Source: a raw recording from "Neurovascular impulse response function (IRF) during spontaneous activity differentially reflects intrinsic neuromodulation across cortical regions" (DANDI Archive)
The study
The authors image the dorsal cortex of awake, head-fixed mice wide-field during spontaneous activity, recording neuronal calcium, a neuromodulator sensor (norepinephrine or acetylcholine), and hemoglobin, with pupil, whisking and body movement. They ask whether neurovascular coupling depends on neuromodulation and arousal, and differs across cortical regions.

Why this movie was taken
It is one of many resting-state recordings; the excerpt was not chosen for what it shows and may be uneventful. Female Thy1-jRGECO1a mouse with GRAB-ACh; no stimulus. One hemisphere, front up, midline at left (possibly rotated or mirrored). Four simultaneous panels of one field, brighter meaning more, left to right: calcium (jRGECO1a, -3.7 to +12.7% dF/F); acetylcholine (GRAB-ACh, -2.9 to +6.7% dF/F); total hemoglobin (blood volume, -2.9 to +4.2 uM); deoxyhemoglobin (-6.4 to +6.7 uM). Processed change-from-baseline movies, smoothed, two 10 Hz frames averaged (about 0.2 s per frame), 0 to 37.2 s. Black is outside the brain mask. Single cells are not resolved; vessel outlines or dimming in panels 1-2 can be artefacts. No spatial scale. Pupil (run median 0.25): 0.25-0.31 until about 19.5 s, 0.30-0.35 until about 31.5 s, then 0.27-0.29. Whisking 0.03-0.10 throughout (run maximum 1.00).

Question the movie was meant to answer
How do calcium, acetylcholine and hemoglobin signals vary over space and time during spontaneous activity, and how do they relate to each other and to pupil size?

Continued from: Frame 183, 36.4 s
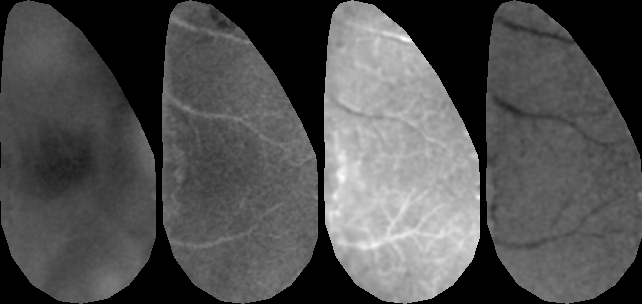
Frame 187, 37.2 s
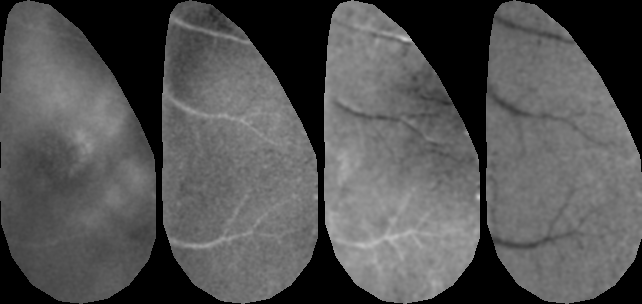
The cortex restarts its firing around the silent medial patch while the wave of blood drains away. A small focus at the patch's posterior edge fires at 36.6-37.0 s but fails to ignite it, suggesting the patch is inhibited or still adapted. Lateral pyramidal neurons fire strongly at 36.8 s; activity then shifts posterolaterally by 37.0 s and occupies frontal and central-lateral cortex by 37.2 s. This could be a travelling wave or sequential thalamic drive.

Blood volume holds until 36.6 s, then falls first and deepest anterolaterally, staying higher along the midline and posterior vessels. Its low under newly active cortex fits a delayed effect of the brief anterolateral lull at 36.4-36.6 s, though shared constriction is possible. Deoxyhemoglobin is lowest at 36.6-36.8 s and then rises, but is still about 1 uM below baseline at 37.2 s, and further below in veins, as the flush ends.

Acetylcholine recovers slightly over central cortex, perhaps exaggerated by blood loss, but stays low in medial frontal cortex as nearby calcium rises. Without a medial burst there is no frontal cholinergic pulse, so cholinergic tone and frontal firing separate again, with the pupil in its narrower period.

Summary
The awake cortex is a set of linked territories sharing a blood supply and cholinergic input. Active neurons normally recruit blood, and extra inflow washes out deoxyhemoglobin. Throughout this quiet rest, firing moved between territories, with brief broad lulls. From the start a medial patch fired in brief bursts every one to four seconds (1.2, 2.4, 6.8, 10.0, 12.6, 14.6, 16.2 s). Between 19.2 and 28.6 s its bursts grew two to three times stronger and longer within nearly the same border, spreading toward the midline at 26.4 s; weaker ones followed (32.2, 35.4 s). Recurrent excitation cut off by inhibition or adaptation could explain this, as could pulsed thalamic or sensory input. Acetylcholine pulsed with practically every medial burst, highest frontally and hemisphere-wide in the strongest (21.8, 26.6, 28.6 s). Blood volume surged broadly every few seconds (for example near 2, 7, 11, 13.6, 20, 25, 28, 32 and 36 s), favouring midline and posterior vessels. Deoxyhemoglobin fell around each surge and rose as it drained, highest at 31.2 s. At 37.2 s firing occupied frontal and lateral cortex around the still-quiet patch.

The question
Partly. Calcium was patchy and fast, acetylcholine smoother and mainly frontal, blood volume broad with local differences, and deoxyhemoglobin nearly global. Frontal acetylcholine followed medial calcium closely within 0.2 s (correlation about 0.9), yet ignored lateral firing (16.0, 17.8, 37.2 s). In a comparable two-colour system red-sensor crosstalk was about 3-9% (PMC11177117), too little and in the wrong place to explain a frontal peak. Volume often followed activity by about 0.6-1.2 s: it rose anterolaterally after firing there (4.8-7.0, 31.8 s) and medially after bursts (20.0, 27.6 s). The match was loose, however: surges were broad, some began before a burst (0.6, 31.8 s), and blood fell during strong firing (21.6 s), so a shared vascular drive is also needed. The strongest bursts and pulses fell within the wider-pupil period, but smaller ones occurred outside it. Because acetylcholine and medial firing rise together, one excerpt without strong arousal and with imperfect hemoglobin correction cannot show that acetylcholine changes coupling.

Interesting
1. The medial patch repeatedly ignites and falls silent within one border, each time with a frontal acetylcholine pulse (1.4, 10.0, 24.4, 28.6, 35.4 s). It may be one somatosensory area driven by small body movements that also excite cholinergic neurons. I am confident of the pairing, not of the area's identity or the cause. Sensory mapping, body-motion tracking and cholinergic silencing would test this.

2. Lateral or anterolateral firing often precedes a medial burst by 0.2-0.8 s (12.0-12.6, 16.0-16.2, 17.8-18.4, 34.6-35.4 s). The two are not simply opposed, since their calcium is about uncorrelated early on. This could mean shifting thalamic drive or a handover with mutual inhibition. My confidence is moderate. Lagged correlations over full runs, then silencing one territory, would test it.

3. Blood volume dips as about two-thirds of the medial bursts begin, most sharply along frontal and midline vessels (1.2, 21.6, 26.4, 28.4 s). A small movement or venous pressure change could move blood or brain, or arousal could constrict vessels. The dip is more frequent than chance here, but my confidence in any cause is low. Burst-triggered averages with measured brain displacement, vessel diameters and norepinephrine sensing would separate these.

